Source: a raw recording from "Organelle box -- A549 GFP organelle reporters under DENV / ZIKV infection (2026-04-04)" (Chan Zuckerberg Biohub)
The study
Live A549 human lung adenocarcinoma cells, each well carrying one GFP-tagged organelle marker, were imaged in 3D every 6 h on a spinning-disk confocal under three conditions: uninfected, Dengue virus or Zika virus. For this marker there is one well per condition and nine fields per well; fields of one well may overlap and are not independent replicates.

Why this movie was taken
It is one field of the Zika well (D3), part of a systematic collection and not chosen for what it shows. Left panel: GFP-tagged EDC4, a marker for P-bodies, as a maximum projection that may not span the whole cell depth (gamma 0.7, fixed contrast; the brightest parts can saturate). Right panel: label-free phase of the same field, one plane, reconstructed from brightfield. No channel reports which cells are infected. There are 5 frames, at 0, 6, 12, 18 and 24 h after the first; filming began a few hours after virus was added, exact delay and dose not given. 0.352 µm per pixel. Cells can move, divide or detach unseen between frames. Bleaching, drift and focus are not corrected.

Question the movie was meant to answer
In a Zika-virus-exposed well, do the EDC4-GFP signal and the cells' appearance in phase change over 24 h, and if so how, when and in which cells, compared with the uninfected and Dengue wells?

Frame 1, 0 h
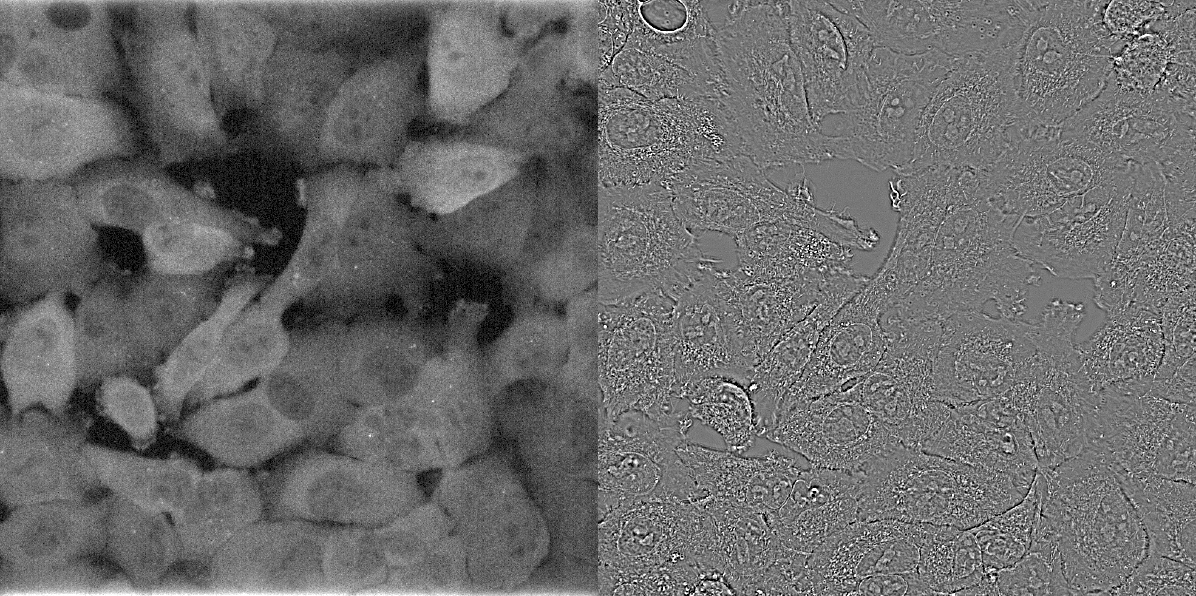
These A549 cells keep part of their mRNA-decay machinery in P-bodies, cytoplasmic condensates of RNA and protein. EDC4 is a scaffold there, helping DCP1 activate the decapping enzyme DCP2 so that XRN1 can degrade the uncapped mRNA. The condensates exchange protein with a soluble pool and depend on the supply of non-translating mRNA. Zika virus replicates its RNA on remodelled ER membranes in the same cytoplasm. In other work, flaviviruses have interfered with P-body assembly or recruited P-body components [PMC10747610], and their 3′ UTRs stall XRN1 [PMC5760640], so the movie asks whether this pool is reorganised.

At this first time point, hours after virus was added, most EDC4-GFP signal is diffuse. Only a few small puncta, probably P-bodies, stand out in some cells, including the elongated cell bordering the largest gap. Haze over nuclei, with darker spots that are probably nucleoli, may include out-of-focus light, autofluorescence or free GFP. Signal differs severalfold between neighbours, probably through uneven expression and cell thickness.

The cells form a spread, nearly confluent layer with granular cytoplasm and clear nuclei. A compact, bright cell beside a lower gap is partly rounded in phase, either dividing or poorly spread, and two contracted, granular cell bodies sit together in the upper right corner. At the upper left a smooth oval void about 15 µm long excludes EDC4-GFP within a spread cell or between cells, so a large vacuole or enclosed space already exists. Nothing yet identifies infected cells, so this is a baseline for the series, not an uninfected state.

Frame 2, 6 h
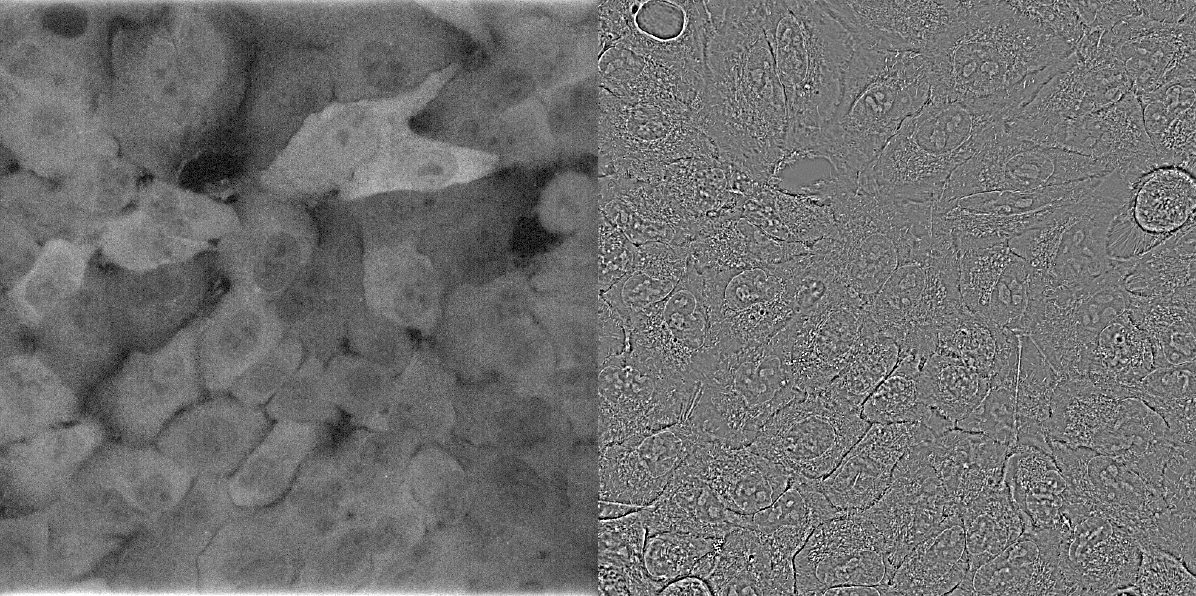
The A549 cells have spread and migrated to close most of the gaps in their layer. The largest opening has shrunk to a small remnant, and cells now occupy the lower gap. Open space normally promotes spreading and movement, and division may have helped; uninfected fields also lose open space over these 6 h, so this needs no viral explanation. Two strongly expressing cells now touch where there was one; the second probably migrated in from above, though a 6 h gap cannot exclude division. The two contracted cells at the upper right are gone from view, with flat cells in their place, so they probably respread. The smooth oval void at the upper left persists.

EDC4-GFP remains mostly diffuse, and the few puncta seen earlier are harder to find. P-bodies may have shrunk or dissolved as their mRNA supply or assembly changed, but so few dim spots could also be lost to noise, focus or bleaching. Two uninfected fields lose puncta over the same interval, so infection is not needed to explain it; a response to changing density or to the start of imaging would fit both.

A cell near a small gap at the right has rounded up with fine fibres still anchoring it, which favours mitotic rounding over death. Its neighbours remain spread with clear nuclei and show no widespread cytopathic effect.

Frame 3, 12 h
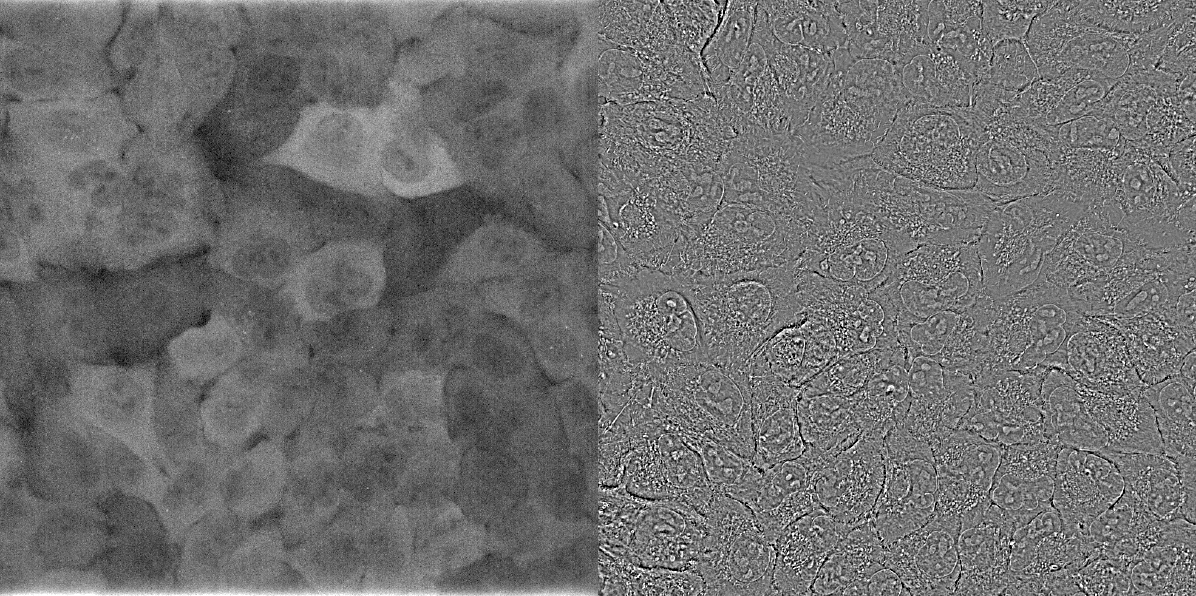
The A549 cells have finished closing their layer. The last remnant openings are gone, and the remaining dark areas in fluorescence are occupied in phase, so they are mostly weakly expressing cells rather than holes. The smooth oval void at the upper left, present at 0 and 6 h, has also disappeared, with spread cells in its place; a large vacuole or enclosed space can therefore resolve without visible damage to the surrounding cells. The two strongest expressers remain together but have drawn in their long tapered ends, probably as neighbours crowd them. In one, EDC4-GFP surrounds a dimmer nucleus and is brightest along one side, as expected for a mainly cytoplasmic protein where cytoplasm is thick or compressed.

EDC4-GFP stays largely diffuse, but a few faint puncta persist beside a compact brighter cell left of centre. If these are P-bodies, the condensates have not been lost everywhere, which weakens the idea of general dissolution; the spots are too few and dim to count reliably.

The rounded cell at the right is no longer visible. It may have divided and respread, though detachment is possible. Cells remain attached with clear nuclei, so productive infection, if present, has not caused obvious widespread damage.

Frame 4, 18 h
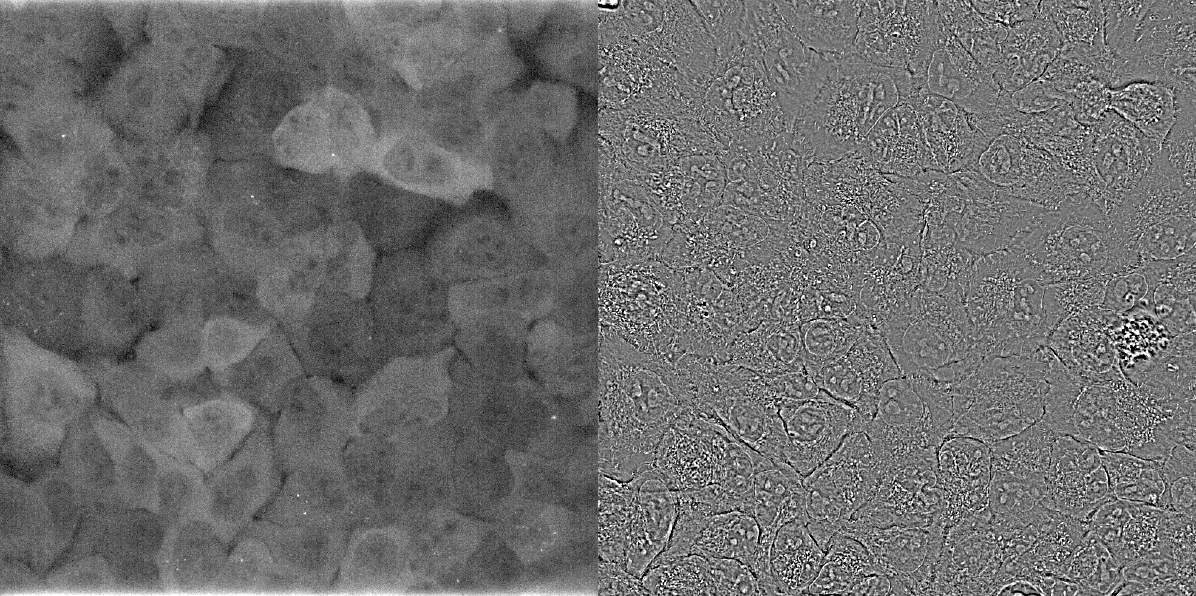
The A549 cells now show more compact EDC4-GFP spots against the still mostly diffuse pool. Single bright puncta are scattered across the layer, and several dimmer ones lie together in a weakly expressing cell at the left edge. If these are P-bodies, condensates are forming or enlarging in some cells, which argues further against the general dissolution suggested at 6 h. Puncta do not track expression, since the strongest expressers show few clear ones; differences in mRNA supply, stress or cell cycle could explain this, but so could autofluorescent vesicles, debris or focus.

One compact, coarsely granular mass in phase on the right looks like a blebbing, dying cell or its remains, without a matching bright EDC4-GFP signal. A single death may be viral or background turnover. Near the upper right, two cell bodies joined by a narrow neck may be separating daughters or retracting cells. The rest of the layer stays attached, with clear nuclei, while neighbours rearrange, so there is still no widespread cytopathic effect.

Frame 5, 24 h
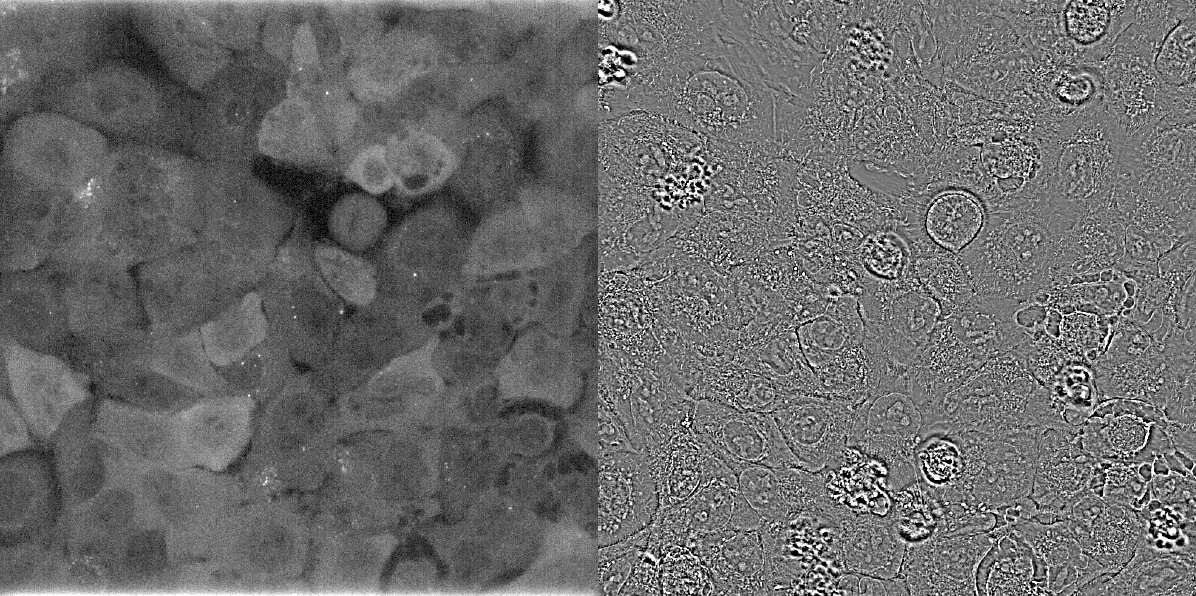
An almost intact A549 layer has become one with scattered dying cells within 6 h. About a dozen coarse, blebbing masses or small rounded bodies are present, and a gap has reopened below the strongest expressers. Some masses overlie evenly labelled, apparently spread cells, so they may be remains resting on the layer rather than cells that died in place. Large, smooth voids also exclude EDC4-GFP. One about 8 µm long lies inside a strong expresser that now looks rounded and is probably a swollen vacuole; crescent-shaped ones around rounded cells are more likely spaces left as cells retract. Smooth voids alone are not specific to damage, since one was present at 0 and 6 h, but they are now more numerous.

Two uninfected fields show no comparable cluster of masses and voids at this time, although a second Zika field does, so crowding or imaging alone is a less likely cause. Late Zika cytopathic effect fits, as Zika can induce vacuolating, paraptosis-like death and A549 apoptosis; that apoptosis is usually reported from about 48 h [PMC8835863], so this would be early, and infection is not measured.

One smooth, round cell has a dim central bar, as if chromosomes exclude EDC4-GFP, so it is probably in mitosis.

A few clusters of bright puncta coincide with granular masses, suggesting autofluorescent or aggregated debris, but most masses have none. More isolated puncta lie outside the masses, in spread cells, and could be P-bodies or vesicles. The 18 h suggestion of growing condensates therefore remains possible. Most EDC4-GFP remains diffuse.

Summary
P-bodies gather EDC4 with decapping enzymes and non-translating mRNA, exchanging protein with a soluble pool. Zika replicates on ER membranes in the same cytoplasm, so infection could shift that balance. In these A549 cells EDC4-GFP was mostly diffuse throughout, with severalfold differences between neighbours. A few puncta, probably P-bodies, were visible at 0 h, and very few at 6 and 12 h. From 0 to 12 h the cells spread and migrated until the layer closed, with one probable mitotic rounding at 6 h and one smooth void present at 0 and 6 h that was gone by 12 h. At 18 h, compact spots were more noticeable and one granular, blebbing cell or remnant appeared, while the rest of the layer stayed intact. By 24 h about a dozen granular masses or rounded bodies were present, large smooth voids lay within or beside cells, and a gap had reopened. Many cells nevertheless remained spread with clear nuclei, and one round cell was probably in mitosis. The damage fits Zika cytopathic effect, but infection was not measured.

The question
The movie answers this partly. Cell appearance changes clearly: the layer closes without widespread damage through 12 h, shows one probable death at 18 h, and has scattered granular masses and voids at 24 h. A second Zika field shows fewer masses but similar voids at 24 h. Two uninfected fields close their layers and show no comparable damage, and of two Dengue fields one has a local patch of masses and voids at 24 h while the other has little. Late damage is therefore greater in the virus wells, most so in this field, but with one well per condition that is an association.

EDC4-GFP changes less clearly. Its diffuse distribution persists. The early loss of puncta also occurs in both uninfected fields, so it needs no viral cause. The rise at 18 and 24 h is visible here, with more isolated puncta than in the uninfected fields, but the second Zika field begins with many puncta and loses them outside masses, so it is not a consistent effect of the well. Some late clusters coincide with granular masses, in Dengue as well as Zika, and may be debris or autofluorescence. Infected cells cannot be identified.

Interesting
1. Large voids at 24 h exclude EDC4-GFP, including one in a strongly expressing, rounded cell, yet one smooth void was already present at 0 and 6 h and resolved. Those at 24 h could be ER-derived or endolysosomal vacuoles, or spaces left by retraction. I am fairly confident that the one in the strong expresser is a vacuole, less of those at cell borders, and unsure of origin. ER and lysosome markers with viral envelope staining, imaged hourly, would test this.

2. A few granular masses at 24 h carry bright puncta, whereas most of them, and the one at 18 h, do not. Dying cells may acquire aggregates or autofluorescence as they degrade, the masses may differ in expression, or some may lie above the projected depth. The overlap is moderately certain, its cause is not. Untagged cells, a second emission channel, and DCP1A and caspase-3 staining would separate these.

3. Granular masses sit beside or over spread cells, and one cell is probably mitotic at 24 h. Uneven infection timing or sensitivity could explain this; background death alone is less likely, given the uninfected fields. The patchiness is clear, its cause a guess. A live infection reporter with a death dye, compared with uninfected cells in replicate wells, would test it.

